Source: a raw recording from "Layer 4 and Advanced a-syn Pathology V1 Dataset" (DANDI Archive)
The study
Alpha-synuclein preformed fibrils, which seed Lewy-like aggregates, were injected into mouse primary visual cortex (V1), and neuronal calcium was imaged there in vivo, in layer 4 (3-6 months after injection) and at advanced pathology (11-13 months).

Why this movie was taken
It is one of many recordings collected to follow V1 activity, not chosen for what it shows. Live Scnn1a-Cre:GCaMP8s mouse 1459, 4 months after injection; the file does not say whether it received fibrils or was a control. Two-photon imaging of GCaMP8s, targeted mainly to layer 4 excitatory neurons; it brightens when they fire and does not label aggregates. The run is labelled DG, read as drifting gratings; stimulus times are not stored. Left: fluorescence. Right: same field, dF/F against each pixel's 30th percentile in this clip, 0% (black) to +87% (white), smoothed, dim pixels damped; fine speckle is noise, embossed edges are tissue motion. Raw frames 465-1064 of 1500 at 10 Hz, 4 averaged per frame (0.4 s); clip 0-59.6 s. Rigidly aligned (largest shift 4 px); bleaching not corrected. Scale not recorded; orientation may be rotated or mirrored. Averaging hides fast events.

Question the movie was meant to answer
Which labelled cells, if any, change in calcium signal during this visual stimulation run, when, where, and how are any changes related across the field?

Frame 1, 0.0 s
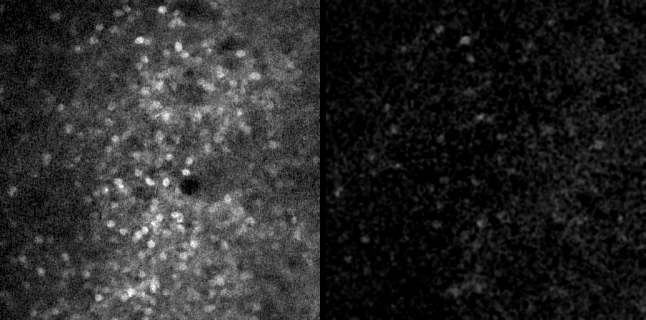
Layer 4 excitatory neurons of mouse visual cortex are being watched in the living brain. They are known to receive visual drive from the thalamus, amplify it through connections with one another under local inhibition, and pass it mainly to layer 2/3. When such a neuron spikes, calcium enters through voltage-gated channels, binds GCaMP8s and brightens the soma; pumps and buffers then bring it back down. Drifting gratings should recruit different subsets as orientation and direction change, so the run tests which cells respond and whether they respond together. Alpha-synuclein pathology could alter that, but this mouse's treatment is unknown and aggregates are unlabelled.

Many compact somata lie in a dense band through the middle of the field, embedded in glowing neuropil of dendrites and axons, with fewer toward the sides. That probably reflects patchy expression or a tilted plane cutting layer 4. The round, unlabelled gap beside the central cells is probably a blood vessel in cross-section.

The network is now near its resting level: dF/F is almost flat, with only a few scattered soma-sized spots modestly raised and a faint neuropil haze. Bright somata in the fluorescence view are therefore not necessarily firing; expression, resting calcium and focus also set their brightness.

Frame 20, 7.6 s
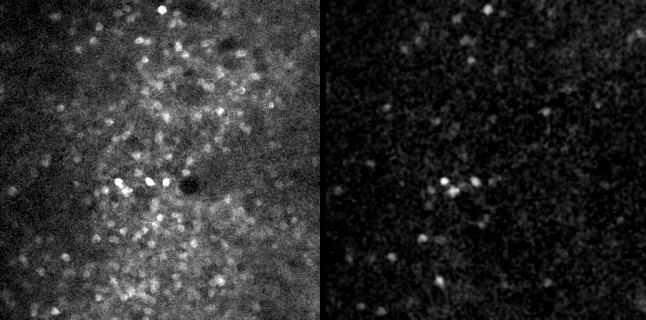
A small subset of layer 4 neurons has begun firing while most labelled neighbours stay near baseline. The strongest lasting activity comes from a short row of somata beside the vessel gap. Its middle cell rises first, by 1.2 s, and the outermost cell joins by 1.6 s, together with a neuron just below the row that reaches about 80% and has halved by 2.8 s. The cell nearest the vessel peaks around 5.2 s and then falls, while the outermost one dips and has recovered by 5.6 s. In mouse cortex GCaMP8s half-decays in about 0.2 s (PMC10060165), so these seconds-long elevations probably reflect continued or repeated bursts.

Other scattered neurons take turns: one toward the upper field peaks near 4 s and decays, one at the upper edge stays raised from about 5.2 s, one on the lower flank peaks around 6.4 s, and two below the row are raised from 6.8 s and strong at 7.6 s. Neuropil rises only by roughly 5-10% around 1.6 s and fluctuates afterwards, far less than these somata, so a field-wide event is a poor explanation. The row's overlapping but staggered activity could reflect shared thalamic or recurrent input with different tuning. Without stimulus times, spontaneous or behaviour-linked firing remains possible.

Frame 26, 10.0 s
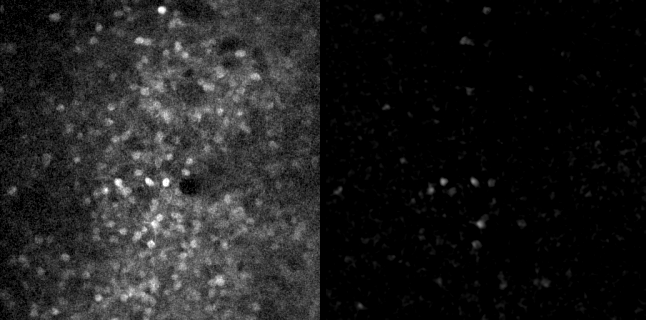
Activity moves between small groups of neurons while the field-wide signal sinks. In the row beside the vessel, the outermost neuron and the one just below it are strong through 8.0 s, then weaken from 8.4 s. The neuron nearest the vessel rises again at 8.8-9.2 s, while the middle one stays raised throughout but declines. This staggered recurrence fits repeated, partly independent bursts better than one shared event. The two neurons further below fade by 9.2 s, as a neuron closer to the row brightens briefly, peaking at 9.6 s. A neighbour nearer still to the row, weakly raised for several seconds, simply holds its level and stands out at 10.0 s because the tissue around it darkens.

At 9.6-10.0 s, dF/F falls almost everywhere, including between somata, so much tissue lies at or below its clip baseline. Falling neuropil input, perhaps at a stimulus or brain-state transition, could do this, but slight focus drift or absorption by changing blood volume could too. The late dimming of the row therefore cannot be read purely as reduced firing.

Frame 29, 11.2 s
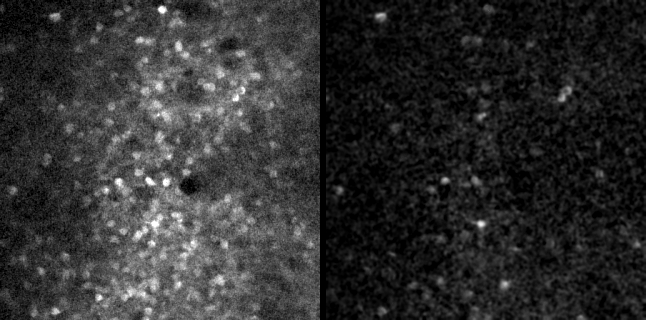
Firing passes to a new set of neurons as the field-wide signal recovers. The cell below the row that had held a weak, steady signal at 10.0 s now climbs and is the strongest in the field from 10.4 s through 11.2 s, which implies sustained spiking. A thin process beside its soma lights up too, probably a proximal dendrite loaded with calcium by back-propagating spikes. The neighbour that brightened briefly at 9.6 s fades.

In the row, the neuron nearest the vessel drops out by 10.8 s while the middle and outermost neurons stay raised, so they are not locked together. At 11.2 s two touching neurons in the upper field switch on together within one 0.4 s frame. Their rim-like signal fits GCaMP8s excluded from the nucleus. Shared input or coupling is possible, but one joint onset cannot show it.

The neuropil returns unevenly, with a clear rise at 11.2 s. Renewed input or reversal of a focus or blood-volume change could explain this; the sharp soma-sized rises stand out from it.

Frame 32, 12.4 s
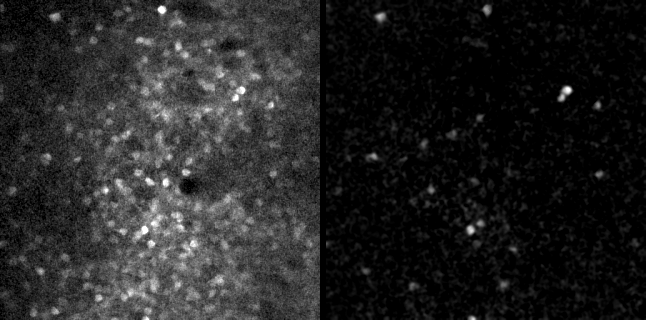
Firing in the touching pair intensifies while the row beside the vessel goes quiet. Both paired neurons climb steeply between 11.2 and 11.6 s and stay high through 12.4 s, with the one farther from the vessel brighter, so continued spiking is likely. Their parallel rise strengthens the case for shared drive or tuning, though signal could bleed between touching somata. Their rim pattern is lost by 11.6 s; a slight focus change or display saturation could fill it in, so it was weak evidence for nuclear exclusion.

Below the row, the previously strongest neuron declines stepwise, while its immediate neighbour switches on at 12.0 s and overtakes it. This handover could reflect different tuning within a local group. A neuron beside the touching pair also joins at 12.0 s, and one at the upper edge strengthens.

The row's outermost and middle neurons fade by 12.0 s. Neuropil falls again by 12.4 s, yet these somata stay raised, so their activity is not simply following the field-wide signal.

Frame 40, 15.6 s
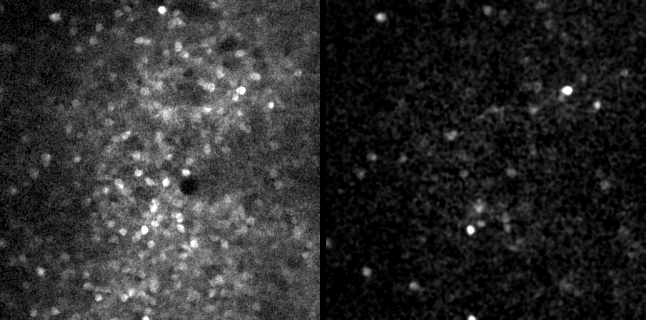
The touching pair separates: the partner nearer the vessel is already falling at 12.4-12.8 s while the farther neuron stays near its maximum, and both dim by 13.6-14.0 s. From 14.8 s only the farther one is clearly firing again, and it is brighter still at 15.6 s while its partner stays faint. This weakens the earlier case for tightly shared drive or coupling; they probably share some input but differ in tuning or threshold. A neuron a short way beyond them climbs during the pair's lull, peaks around 14.8 s and is declining by 15.6 s, so this local group fires in sequence.

Below the row, the neuron that took over at 12.0 s intensifies from 14.0 s and stays high, implying more than three seconds of repeated spiking. Far away, neurons on the upper flank and at the lower margin, active since 11.2-11.6 s, also keep firing, so long bouts are spread across the field. Fainter neighbours below the row join from 14.8 s and neuropil is widely raised by 15.6 s. Input may be returning, though focus or blood volume could contribute. A thin curved line between the dense band and the pair may be an active dendrite or axon, or a tissue edge shifting.

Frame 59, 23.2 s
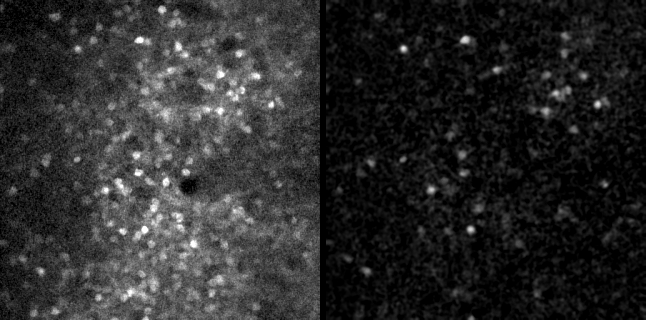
Activity spreads from one dominant neuron to a local group in the upper field, then ebbs and returns with different neurons leading. At 16.8 s the pair's farther member and the long-active neuron below the row stand out against a low background. By 18.0-19.2 s at least four more neurons around the pair brighten as nearby neuropil rises, and others elsewhere join. This clustered recruitment fits shared thalamic or recurrent input, whether visual or brain-state driven.

By 22.0 s somata and neuropil have mostly dimmed together, so reduced drive is plausible, but focus or blood volume could contribute. At 23.2 s several upper neurons recover while the previously dominant one stays weak and a cell immediately beside it slightly exceeds it. Two neurons toward the upper edge are also strong, both returning after activity at about 18-20 s. Changing stimulus preference or adaptation could explain this reshuffling.

The neuron below the row stays near 80% until 21.2 s and then eases to about 58%, still raised at 23.2 s. More than eleven seconds of elevation point to prolonged spiking that is only now easing.

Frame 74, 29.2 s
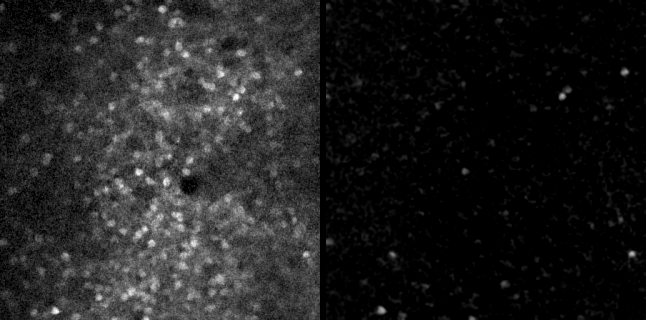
Activity contracts from the upper group to a few scattered neurons, and the touching pair that first fired at 11.2 s leads again, now with its ranks reversed. The group and its neuropil strengthen together to 24.0 s, fitting the shared input proposed earlier. By 25.2 s the soma that had been active beside the pair's farther member fades, and the pair's long-quiet partner takes its place. This couplet stays raised through 28.0 s, but the former partner is now much the brighter, so the two can be recruited together without one always dominating. Overlapping input with different tuning or adaptation would allow that.

By 26.4 s most of the group, the two neurons toward the upper edge and the long-active neuron below the row have faded. A neuron at the far flank joins by 25.6 s, and two widely separated neurons, one at the lower margin and one low on the far flank, rise together by 26.8-27.2 s. These three distant cells then decline in parallel after 28.0 s. They could share stimulus preference, but coincidence is possible.

Neuropil drops by 26.4 s, recovers almost fully at 27.2 s, then sinks until 29.2 s, when these survivors weaken too. Drive may be waning, though focus or blood volume could contribute to the common decline.

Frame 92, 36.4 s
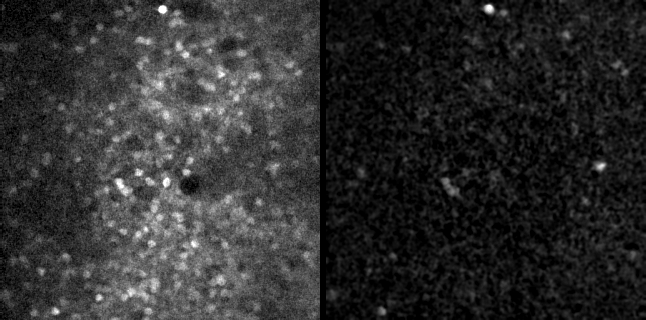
Firing restarts in a sparse, widely scattered set of neurons, without the clustered upper-field recruitment seen earlier. The surviving couplet is nearly silent by 30.4 s, just as a neuron far out on the vessel's other side from the row switches on. It stays strong to 32.8 s, weakens at 34.0-35.2 s and fires strongly again by 36.4 s, suggesting two separate bouts.

The upper-edge neuron returns at 31.6 s, dips, then climbs from 34.0 s to become the strongest cell, implying prolonged spiking. The far-flank neuron peaks around 32.8 s and again at 35.2 s, then fades as the upper-edge cell peaks, so they are not locked together. The row's outermost neuron reactivates at 34.0 s, joined by its neighbour just below by 36.4 s. These two were also co-active near 8 s, so they may share tuning.

Neuropil recovers in fluctuating waves, first mainly in the lower field at 31.6 s, yet the upper group brightens only faintly. Diffuse input, or focus or blood-volume change, evidently does not determine which neurons fire.

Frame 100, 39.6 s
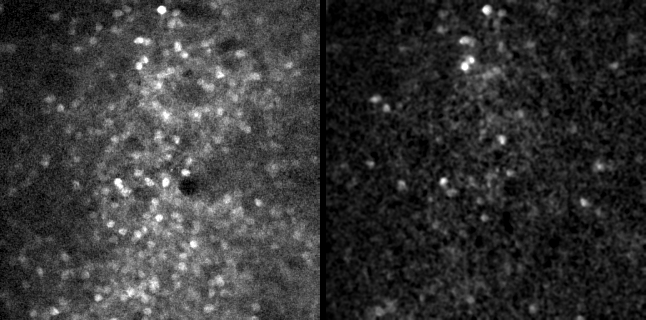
Layer 4 firing shifts from a sparse, scattered set back to local recruitment in the upper field. One upper neuron is weakly raised from 37.6 s, then rises steeply between 38.4 and 38.8 s, and a soma almost touching it joins only at 39.6 s. An adjacent couplet toward the upper edge is already active from 38.0-38.4 s. This staggered build-up suggests shared or recurrent drive reaching cells with different thresholds or tuning.

Elsewhere, a neuron between the upper group and the vessel switches on by 37.6 s and persists, and two flank neighbours turn on in sequence, the second by 38.4 s. The row's outermost neuron strengthens steadily, while its neighbour just below fades by 37.2 s and regains its earlier level only at 38.8-39.2 s. They are active in the same periods but not in step, which fits partly shared input. The neuron across the vessel declines as the upper-edge cell keeps firing.

Neuropil is still low at 38.0 s, when several somata are already active, and rises broadly by 39.2 s, most in the upper middle field where the group is firing. Those onsets therefore do not simply follow a field-wide brightening, although the later increase could include focus or blood-volume change.

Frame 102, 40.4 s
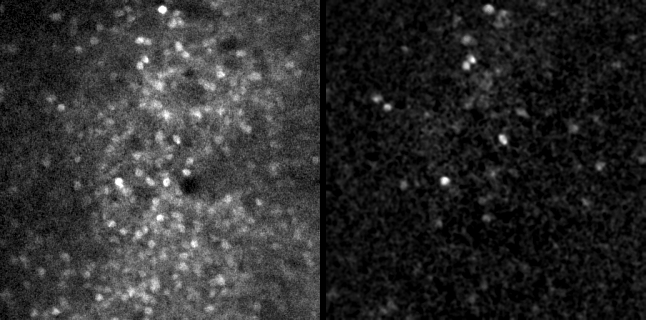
Layer 4 activity narrows to a few strongly firing neurons as the brief field-wide rise reverses. The neuron between the upper group and the vessel brightens by 40.0 s and stays high, and the row's outermost neuron strengthens through 40.4 s. The two are well apart, so shared tuning is possible but unproven. The outermost cell's neighbour just below it fades almost to background as the outermost peaks, so any drive they share does not set their timing.

In the nearly touching upper pair, the late joiner peaks at 40.0 s and is the brighter cell by 40.4 s as the first to fire declines. This fits overlapping input with different timing or adaptation. The upper-edge cell and the couplet near it also weaken, as do two neurons across the vessel.

Neuropil falls broadly by 40.4 s. Drive may be waning, but focus or blood volume could contribute to the weaker dimming; the neurons that strengthen against this fall are probably still spiking.

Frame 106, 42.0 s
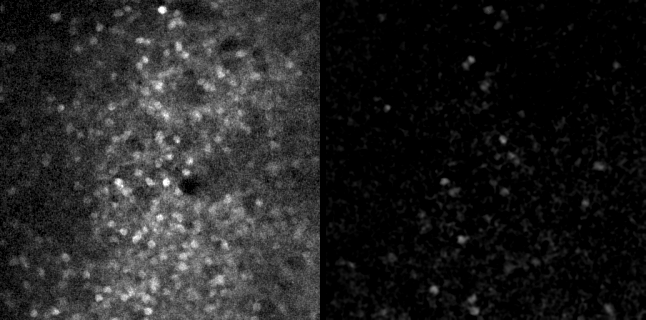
Firing in the layer 4 neurons that were active at 40.4 s now subsides, and no strong group replaces them. The row's outermost neuron weakens sharply from 40.8 to 41.2 s. The neuron between the upper group and the vessel holds longer, dimming clearly only by 42.0 s, so the two probably do not stop spiking together. Both members of the nearly touching upper pair decline steadily, the late joiner remaining the brighter. The outermost neuron's neighbour just below it brightens briefly at 41.2 s, as the outermost one declines, which fits partly independent bursts.

Neuropil drops below baseline across most of the upper field and near flank, but less in the lower field, where a few somata are weakly raised by 42.0 s. Waning drive could explain the dimming, but this gradient, with lower somata looking crisper, also fits a small tilt or focus shift. The weak lower signals are therefore not secure evidence of new firing.

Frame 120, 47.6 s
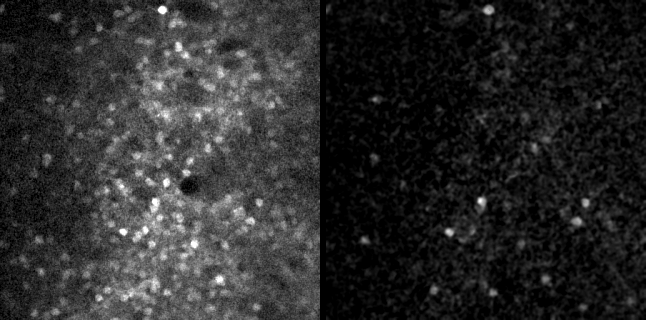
A small set of layer 4 neurons starts firing again after the near-silence at 42.8 s, and its members wax and wane together more than most groups so far. Two separate neurons below the row rise together between 42.8 and 43.6 s and remain on at 44.0 s while neuropil is still very low, so focus or blood volume is a poor explanation. A neuron well across the vessel joins strongly by 44.8 s.

All three are weaker at 46.8 s, when a neuron toward the lower margin is strongest after peaking at about 46.0 s, and brighter again by 47.6 s as that neuron declines. Because neuropil was no lower at 46.8 s than at 44.0 s, the shared lull probably reflects less spiking. Shared tuning or a common input could link these distant cells, but two bouts cannot prove it.

By 47.6 s a neighbour of the across-vessel neuron and the upper-edge cell are also raised as neuropil rises broadly. Wider input may be returning, though optical change could add to that haze. Of the weak lower-field signals at 42.0 s, most faded by 42.8 s, in keeping with the caution about them, but one cell stays raised throughout and was probably firing.

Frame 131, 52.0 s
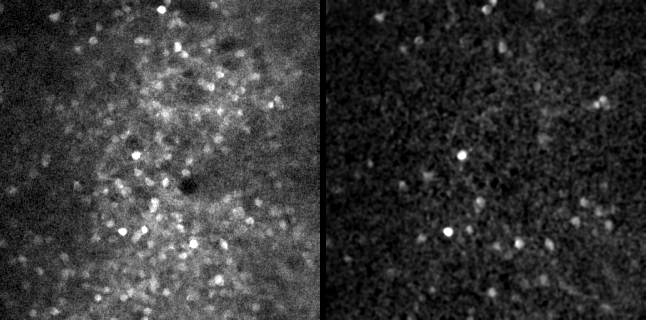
The shared bout breaks up into one persistently firing neuron, followed by a new, wider round of recruitment. Of the two neurons below the row, the one farther from the vessel becomes the strongest in the field by 48.4 s and stays so through 52.0 s, implying sustained or repeated spiking. Its partner weakens to a modest signal, and the neuron across the vessel and its neighbour fade almost to background by 50.4 s. This divergence weakens my earlier suggestion that these distant cells share tuning; a brief common input is a better guess.

Two neurons in the lower field on the vessel's far side rise briefly at 49.6 s. Another neuron, set back from the vessel toward the upper field, then climbs from 50.4 s to very strong by 52.0 s. Its rise begins while neuropil is low, so it probably reflects real firing. Two separate neurons below the vessel join at 51.2 s, and a couplet at the far flank is raised by 52.0 s as neuropil brightens broadly. Renewed input is plausible, although focus or blood volume could inflate the weaker, widespread signals, including the across-vessel cells' partial return.

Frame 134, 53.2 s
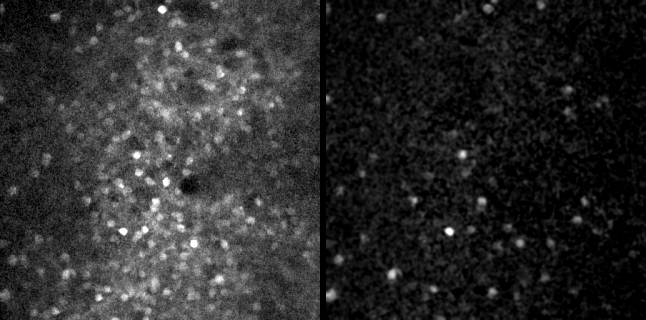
Layer 4 activity moves away from the cells across and below the vessel to a small group on the opposite lower flank. One neuron there, quiet at 52.0 s, is faintly raised at 52.4 s, then rises steeply and stays strong at 52.8-53.2 s, implying continued spiking. Two dimmer neighbours nearer the field's edge also brighten by 52.8-53.2 s. Their closeness and near-coincident onsets fit a shared local input, though one onset cannot establish it.

Meanwhile the neuron set back from the vessel begins a gradual decline, from near its maximum at 52.4 s to about 65% at 53.2 s, while the persistent neuron below the row stays strong. The two are therefore no longer moving together. The far-flank couplet fades too, and the cells across and below the vessel weaken mostly by 53.2 s.

That last decline accompanies a neuropil drop, deepest on the vessel's far side. Waning regional drive could cause it, but tilt, focus or blood-volume change could too. The flank neuron's sharp rise in the raw fluorescence is better evidence of firing.

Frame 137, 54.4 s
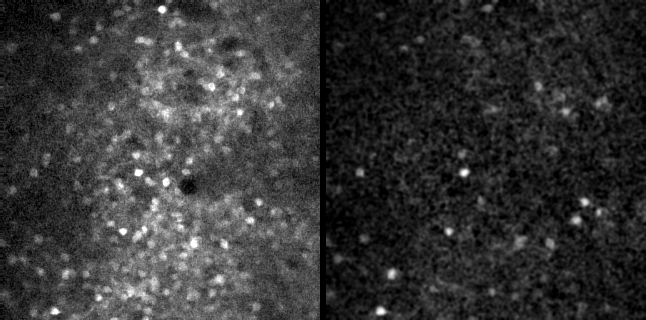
Layer 4 firing shifts to a different set of neurons, and a local trio across the vessel recruits in sequence. A neuron immediately beside the set-back cell, lying between it and the row, is weak at 53.2 s, fires strongly by 53.6 s and stays high as the set-back cell keeps fading. It is not one of the row's own neurons, whose outermost member stays silent. This fits different tuning or adaptation in close neighbours. The persistent neuron below the row eases gradually, from about 85% at 53.2 s to 67% at 54.4 s, so its bout of more than six seconds is winding down rather than ending.

Across the vessel, one neuron strengthens by 53.6 s, its neighbour climbs until 54.4 s, and a third joins by then, suggesting shared drive reaching cells with different thresholds. On the lower flank, the leading neuron keeps firing while its two dimmer neighbours fade and another toward the margin rises steadily, weakening the case for one shared local input.

Neuropil brightens across the field by 54.4 s, and several upper-field cells with it. Renewed drive is possible, but optical change could inflate that weaker signal; the neuron beside the set-back cell switched on before it.

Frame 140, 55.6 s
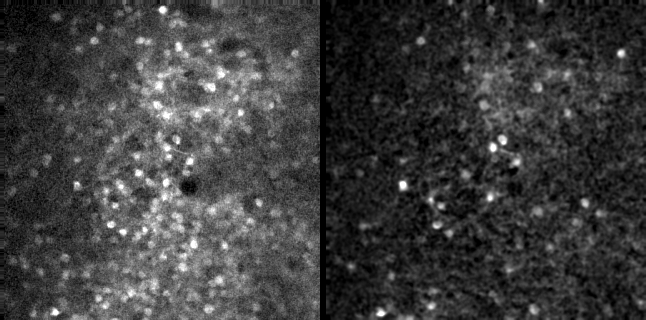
Layer 4 activity passes toward a new cluster around the vessel during the largest neuropil rise so far, but the brain also moves, so not every new signal is secure firing. At 54.8 s neuropil dips slightly, and the neuron between the set-back cell and the row begins a decline that leaves it partly raised at 55.6 s. The lower-flank leader fades too, while its neighbour toward the margin stays strong. Across the vessel the trio dwindles unevenly, its second member, the brightest at 54.4 s, lasting best.

From 55.2 s three neurons on the vessel's upper side brighten and strengthen by 55.6 s, as do a near-flank neuron, several cells beside the row and a neuron at the far upper flank. A thin process appears among the vessel-side trio, possibly a calcium-loaded dendrite. Neuropil climbs at the same time to roughly 15% above baseline and in every part of the field, most in the upper middle. Shared input could recruit cells and neuropil together, perhaps with arousal or movement. However, dark edges beside some somata, and upper and lower tissue displaced by different amounts, indicate motion, so cells and the process could have entered focus.

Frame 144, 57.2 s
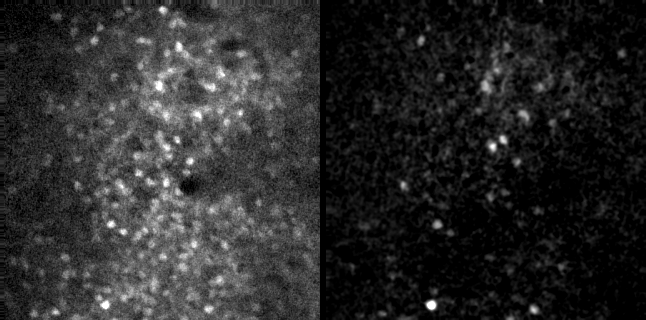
Firing in the vessel-side group narrows to two persistent neurons, while a neuron at the lower margin becomes the strongest in the field. The persistent pair stays bright through 56.8 s, dimming only slightly by 57.2 s, so sustained or repeated spiking is more likely than the brief motion suspected at 55.6 s. Their third companion drops by 56.0 s and remains modest, and the thin process is nearly gone by then. That brevity favours the process having passed through focus, though a short dendritic calcium signal remains possible.

The near-flank neuron holds to 56.4 s, then fades, as does the cell beside the vessel. A neuron below the row peaks at 56.4 s. The lower-margin neuron, already rising at 55.2 s, climbs steadily to its maximum at 56.8 s and stays there at 57.2 s while its neighbour nearer the flank fades, so close neighbours again diverge.

The field-wide neuropil surge lasts until 56.4 s and collapses by 57.2 s, least in the upper field, where a few somata brighten modestly. Drive may be waning, but somata look smeared, so motion or focus could contribute; the lower-margin cell strengthens against this fall.

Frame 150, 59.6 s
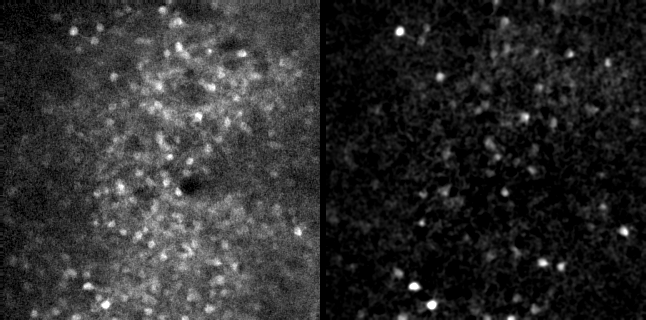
Layer 4 firing leaves the vessel-side pair and spreads through scattered local groups as the clip ends, while the imaged plane itself probably changes. The pair dims from 57.6 s and is weak by 58.8 s. Near the lower margin, the strong neuron keeps firing while a close neighbour, modestly raised at 57.6 s, switches on sharply at 58.0 s and stays high; a third, dimmer cell strengthens by 58.8 s and then wanes. This sequence suggests shared input reaching cells with different thresholds or tuning.

From 58.8 s a neuron high on the near flank rises to become very strong, and two neighbours in the lower field across the vessel also brighten, one leading. A neuron nearer that edge climbs until 59.6 s. Several of these begin while neuropil is low, so field-wide brightening cannot explain them. Focus is a better rival: from 57.6 s about one resting soma in five has lost over 30% of its contrast, far more than in earlier dips, and row neurons sink below baseline. Their dimming is not proof of silence, and some newcomers, such as the cell bordering the altered vessel outline, may have moved into the plane.

Upper-field neuropil recovers by 59.2 s. Across the clip, sparse, staggered bouts outnumber stable partnerships; without stimulus times, none can be assigned to a grating.

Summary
Layer 4 excitatory neurons receive thalamic drive, amplify it through recurrent connections under local inhibition, and pass it mainly to layer 2/3. Spiking admits calcium, which brightens GCaMP8s. In this movie the network starts near rest at 0 s, then fires in sparse, staggered bouts while most labelled neurons stay near baseline. A row beside the vessel leads until about 10 s. A touching upper pair switches on together at 11.2 s and has separated by 15.2 s; its farther member and a distant neuron below the row then dominate to about 21 s. A wider upper-field group brightens with its neuropil at 18-20 s and again at 23-24 s. The touching pair leads again at 25-28 s, its former lesser partner now brighter, before scattered neurons take over. Local upper recruitment returns at 39.6 s, followed by near-silence at 42.8 s. Distant cells share a bout at 44-48 s, and one below the row continues to about 55 s. Activity then moves through lower-flank, across-vessel and lower-margin cells. At 55.2-56.4 s neuropil surges field-wide to about 15% above baseline, the clip's largest rise, as the tissue moves; from 57.6 s a lasting focus change probably makes some apparent recruitment and silence insecure.

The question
The movie answers this partly. It clearly shows that individual neurons change, when and where: the touching pair's farther member and a neuron below the row at 15.6 s, the upper-edge cell and nearly touching upper couplet at 39.6 s, and another neuron below the row at 53.2 s, against a nearly flat 0.0 s. Activity is sparse: of about 150 somata that become active, typically only eight at a time stand more than 25% above their surrounding neuropil. Relationships are mostly brief overlaps and handovers. Local groups do form, but over the clip neurons within about four soma widths are no better correlated than chance, and there is no whole-field synchrony of somata. Without stimulus times, visual responses cannot be separated from spontaneous or behaviour-linked firing: a spontaneous run from the same mouse, apparently in another field, shows similar sparse bouts and neuropil swings. Nothing can be attributed to alpha-synuclein.

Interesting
First, close neighbours repeatedly part company while distant cells can match. The touching pair's farther member follows the neuron far below the row (r about 0.86 after neuropil subtraction) more closely than its own partner (0.51). This could reflect the largely intermixed tuning of mouse V1, where clustering is weak (PMC4974656). I am fairly confident of the divergence, but not its cause, since the match rests mainly on one long shared period. Stimulus-aligned tuning curves over repeated trials would test it.

Second, some neurons stay bright for many seconds: one below the row exceeds 50% from 12.0 to 24.0 s, another from 47.6 to 55.6 s. Prolonged drive, recurrent amplification or altered excitability could sustain them. The persistence is clear, and a bout just as long in the spontaneous run shows that gratings are not required, but the cause is speculative. Full-rate spike inference, simultaneous electrophysiology and comparison with identified control and fibril-injected mice would help.

Third, neuropil rises and falls widely while individual somata often ignore it, as at 12.4 and 44.0 s. Brain state could modulate diffuse input separately from cell-specific drive, and the surge at 55-56 s, coinciding with tissue motion, may mark arousal or movement. Confidence is moderate for the dissociation and low for its origin, since focus and blood volume could contribute. Pupil and running records, with a calcium-independent reference fluorophore, could separate these.

